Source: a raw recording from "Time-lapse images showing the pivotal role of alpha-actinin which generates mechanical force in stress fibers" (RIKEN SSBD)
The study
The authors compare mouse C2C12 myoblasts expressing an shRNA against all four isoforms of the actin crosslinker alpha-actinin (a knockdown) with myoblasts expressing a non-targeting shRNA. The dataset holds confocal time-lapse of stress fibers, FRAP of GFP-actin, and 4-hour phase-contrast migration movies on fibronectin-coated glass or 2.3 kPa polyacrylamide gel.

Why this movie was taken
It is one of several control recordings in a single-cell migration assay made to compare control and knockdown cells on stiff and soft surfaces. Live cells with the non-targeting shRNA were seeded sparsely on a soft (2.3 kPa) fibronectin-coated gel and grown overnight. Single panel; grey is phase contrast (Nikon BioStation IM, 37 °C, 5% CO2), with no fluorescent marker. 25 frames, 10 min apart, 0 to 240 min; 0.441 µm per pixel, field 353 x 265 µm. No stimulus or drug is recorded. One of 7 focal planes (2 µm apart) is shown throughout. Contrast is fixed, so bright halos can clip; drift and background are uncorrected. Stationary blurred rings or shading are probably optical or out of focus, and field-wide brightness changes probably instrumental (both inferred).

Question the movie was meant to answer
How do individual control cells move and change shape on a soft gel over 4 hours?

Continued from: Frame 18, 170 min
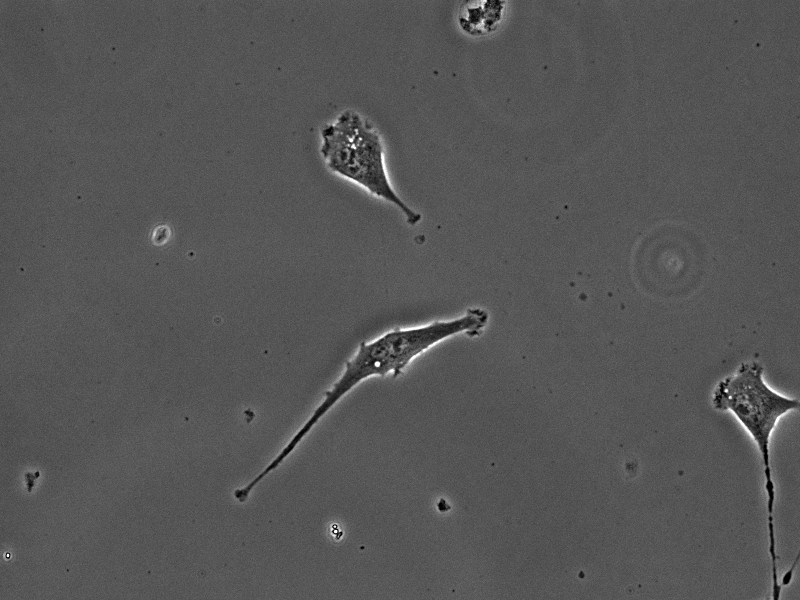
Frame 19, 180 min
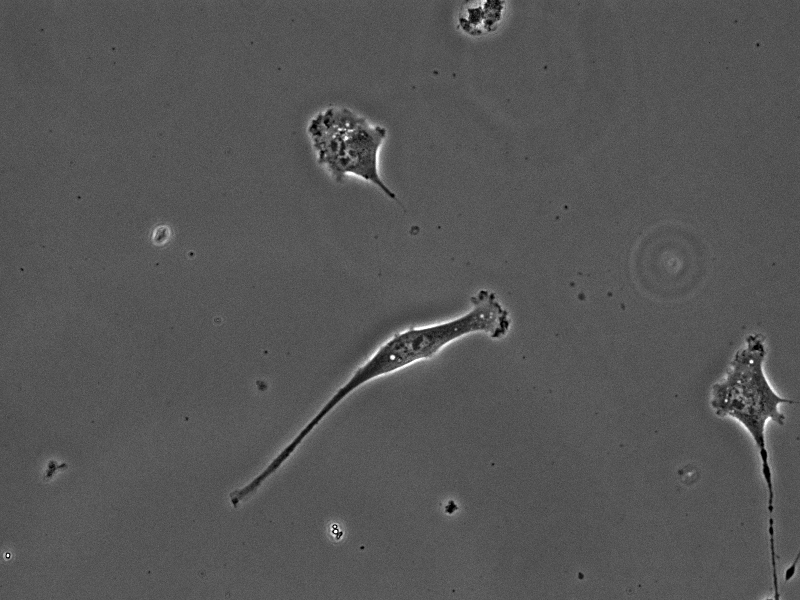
The tail-bearing central daughter now favours its flared corner, tipping the balance I described at 170 min. That fan advanced about 10 µm and widened from roughly 12 to 21 µm, with dense ruffles along its rim and bright vesicles behind it. The body followed by about 7 µm and its flank spurs disappeared, so contraction is probably drawing the cell toward the fan. The tail tip lost its ruffled knob yet still crept about 3 µm the other way; this rear has not released.

The leading sister's rear partly let go: its tail tip withdrew about 14 µm, leaving a fine, probable retraction fibre. Its front advanced about 5 µm and spread into a broad ruffled arc with a new side corner, perhaps fed by cytoplasm from the shortening tail.

The neighbour's upper daughter pushed one ruffle forward about 12 µm as its side arm shrank to a thread. Its nucleus barely moved, and the thinning, beaded tether still holds, possibly restraining it.

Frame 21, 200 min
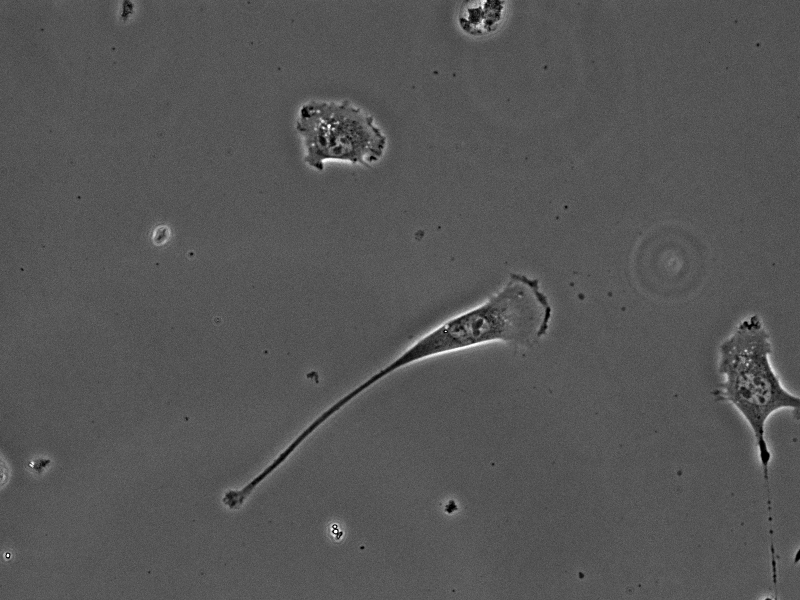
The tail-bearing daughter has turned its fan into a true front and is now travelling, confirming the preference at 180 min. Protrusion led: the fan advanced about 12 µm by 190 min, then 6 µm, spreading into a thin lamellipodium about 33 µm wide. The nucleus followed about 9 µm, then 15 µm, as myosin contraction probably drew it forward. The tail thinned and lengthened rather than releasing, and its tip regained a small ruffled knob, so this rear still grips. The bright vesicles shrank or faded, as maturing macropinosomes might, though focus could contribute.

Its sister again lost clear polarity. It absorbed its tail, and by 200 min a second ruffled edge had spread on that side, leaving a smooth, probably tensed rear edge between the two. Its nucleus moved only about 5 µm.

The neighbour's upper daughter advanced its ruffle about 9 µm while one flank shrank to spikes and its thread-like side arm thickened again. Its tether has thinned to a dotted line without obvious recoil, so abscission remains unproven.

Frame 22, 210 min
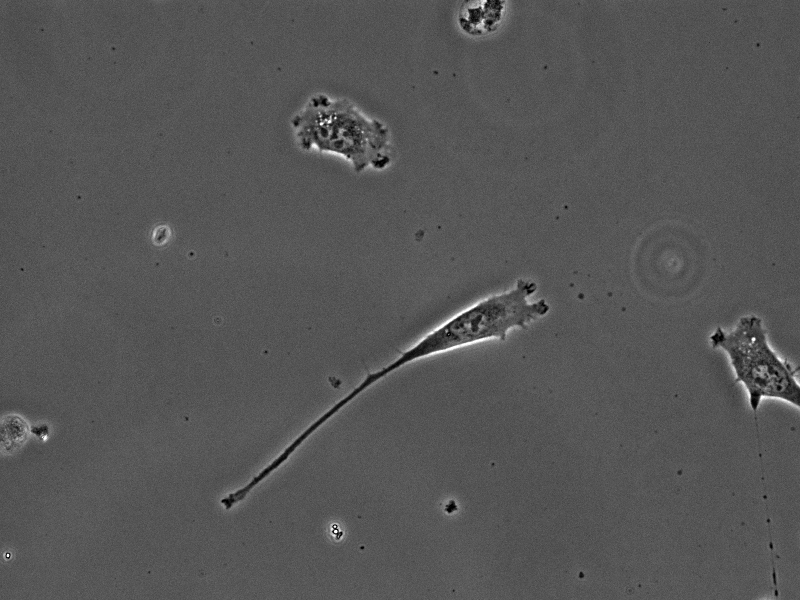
The tail-bearing daughter's broad front has broken up, pausing its travel. Its lamellipodium split into two ruffled prongs and the sheet beside them drained back, with no net advance at the tip. Local loss of adhesion or actin support probably let contraction pull in the rim. The nucleus moved only a few µm, and the tail still grips, though its terminal knob shrank and fine spikes appeared near its base.

Its sister remains split between ruffles at both ends. One lower corner withdrew while the smooth edge between the fronts moved inward, and the nucleus shifted only about 4 µm, fitting opposed traction.

The neighbour's upper daughter absorbed the stretched base of its tether, pulling that apex in by about 24 µm to a dense stub. Its nucleus moved about 8 µm toward the thickened side arm, and a new ruffled knob formed beside the old front, so its direction is changing. A fine beaded thread still meets the stub, leaving abscission unproven.

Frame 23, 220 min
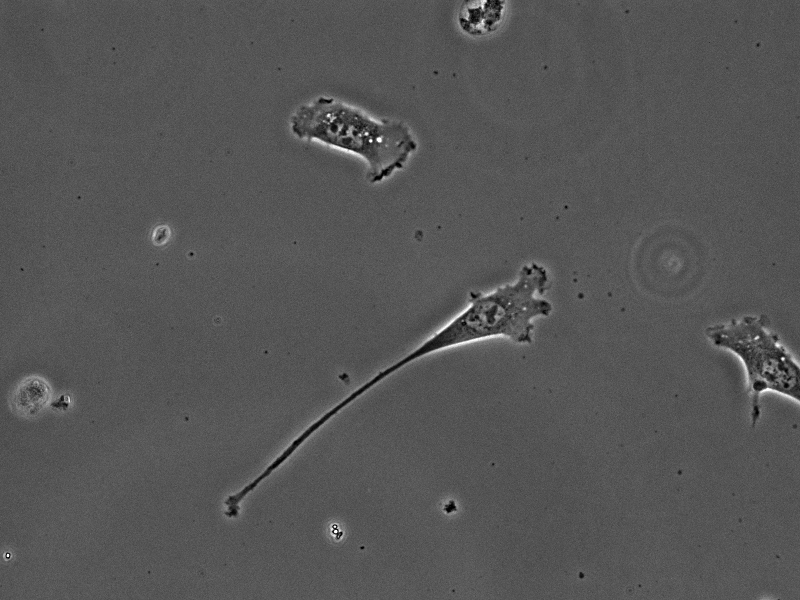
The neighbour's upper daughter has probably separated from its sister: the beaded tether disappeared within 10 min. A thickened, roughly 15 µm process with a dense swelling now stands there, so recoiling membrane and beads probably collected in it. A new dense body about 5 µm across at its base could be gathered remnant or folded cortex. The break itself was not seen. The new knob and old front merged into one ruffled edge, while the nucleus moved about 4 µm toward the side arm, so its direction remains mixed.

The tail-bearing daughter's loss of front was brief. Its upper prong advanced about 9 µm and a third lobe formed, rebuilding a front about 34 µm wide, and the nucleus caught up by about 9 µm. The tail holds, its terminal knob enlarged again.

Its sister now favours one end: that side spread into a broad, ruffle-rimmed fan, advancing about 11 µm, while the opposite edge stayed put. The nucleus moved only about 4 µm, so protrusion is again leading.

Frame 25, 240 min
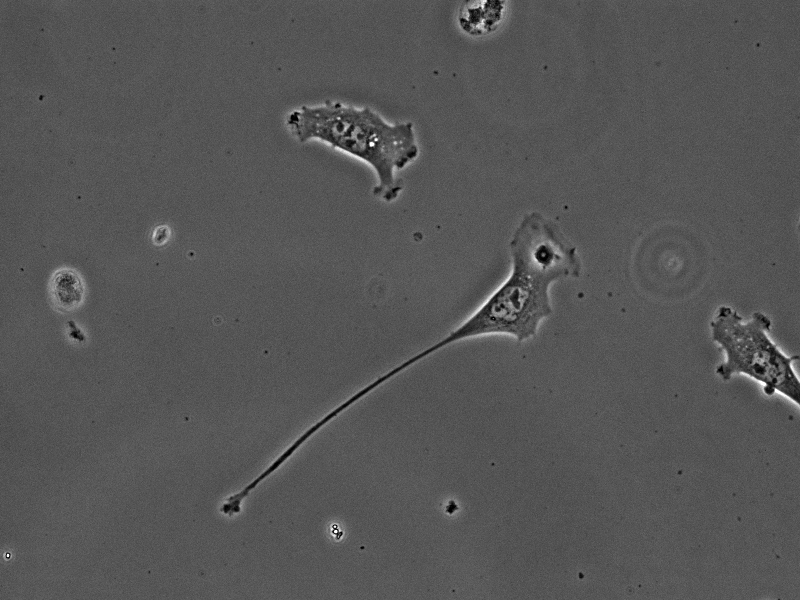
The tail-bearing daughter has recommitted to forward travel but turned its front. By 230 min a thin sheet had filled the gaps between its prongs; its upper lobe then surged about 17 µm, while the lower lobes withdrew to a spur. The nucleus followed steadily, about 10 µm in all, and the gripping tail lengthened and thinned to roughly 120 µm. A dense body about 9 µm across appeared in the new lobe within 10 min: a closing dorsal ruffle, a large vacuole or a settled floating particle are all possible.

Its sister's favoured fan did not become a lasting front. It split into two ruffled corners, one advancing about 8 µm as an arm, while the opposite end stayed active and the nucleus moved only about 3 µm.

The neighbour's upper daughter thinned and then absorbed its remnant process, supporting separation, while the dense body at its base persisted as a round knob on the cell edge, so gathered tether remnant is somewhat likelier than a brief cortical fold. The nucleus moved about 6 µm toward the ruffled edge.

Over four hours, these control cells protruded readily, but travelled only when one front prevailed, with division interrupting migration.

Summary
These control myoblasts move by mechanical competition: actin probably extends several arms, adhesions anchor them, and myosin contraction draws the body along when one front prevails and the rear yields or stretches. None of these molecules was imaged. From 0 to 80 min two multipolar cells extended, lost and replaced fronts; the central cell travelled slowly, with its long tail held. By 70 to 80 min their nucleoli faded, a probable sign of prophase, while both were still spread. At 90 to 100 min both withdrew most arms and rounded for mitosis, keeping a few thin processes. Furrows were visible at 110 min, and by 130 min all four daughters were flattening and re-spreading. Sisters then crawled apart on stretched tethers. The central tether gave way by 160 min; the neighbour's thinned and disappeared by 220 min, although neither break was seen directly. Afterwards the tail-bearing daughter made a front that broke up and re-formed, and moved about 45 µm from 180 to 240 min despite turning. Its sister, with ruffles at competing ends, made little net progress.

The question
The movie answers this partly. Before division, the cells moved intermittently: protrusion was quick, nuclear advance slower, and fronts often collapsed (0 to 80 min). After division, shapes ranged from spindle to fan to multipolar, and travel depended on one dominant front. The clearest evidence is the tail-bearing daughter at 180 to 240 min, contrasted with its nearly stationary sister. However, mitosis occupies the record from about 70 to 130 min, and tethers joined the sisters for longer, so rounding and daughter separation should not be counted as ordinary migration. Only two starting cells can be followed, one partly out of view, and this recording alone cannot show effects of stiffness or alpha-actinin.

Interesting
1. The central tail survived mitosis, passed to one daughter and guided its spreading (120 to 150 min); at 240 min its tip lay roughly 10 µm from its 0 min site. Another control on the same gel also kept a long process through rounding and refilled it. Retraction fibres act as such a memory in other cultured cells (PMC7614879). Persistence is clear, adhesion-based memory moderately likely. Test by imaging paxillin and active integrin, and by laser-cutting tails during mitosis.

2. Sister traction loads the intercellular bridge: recoil at 160 min shows the central tether was under tension, about 50 min after furrowing, but the neighbour's lasted about twice as long without obvious recoil. Tension could rupture the bridge, as in fibroblasts lacking a midbody (PMC5823655), or delay ESCRT-III abscission, as in epithelial cells (PMC9730121). Confidence is moderate for tension, low for either effect. Test with midbody and ESCRT-III markers, traction microscopy and adhesion blocking after furrowing.

3. Daughters carried denser ruffles and more bright vesicles than the mother at 0 min, prominent at 180 min. In the other dividing control, a daughter also gained bright vesicles within about 40 min of furrowing. Post-mitotic spreading might favour ruffling and macropinocytosis. The difference is visible, but vesicle identity is uncertain and few cells were seen. Test with fluorescent dextran uptake and membrane markers in dividing and non-dividing cells.

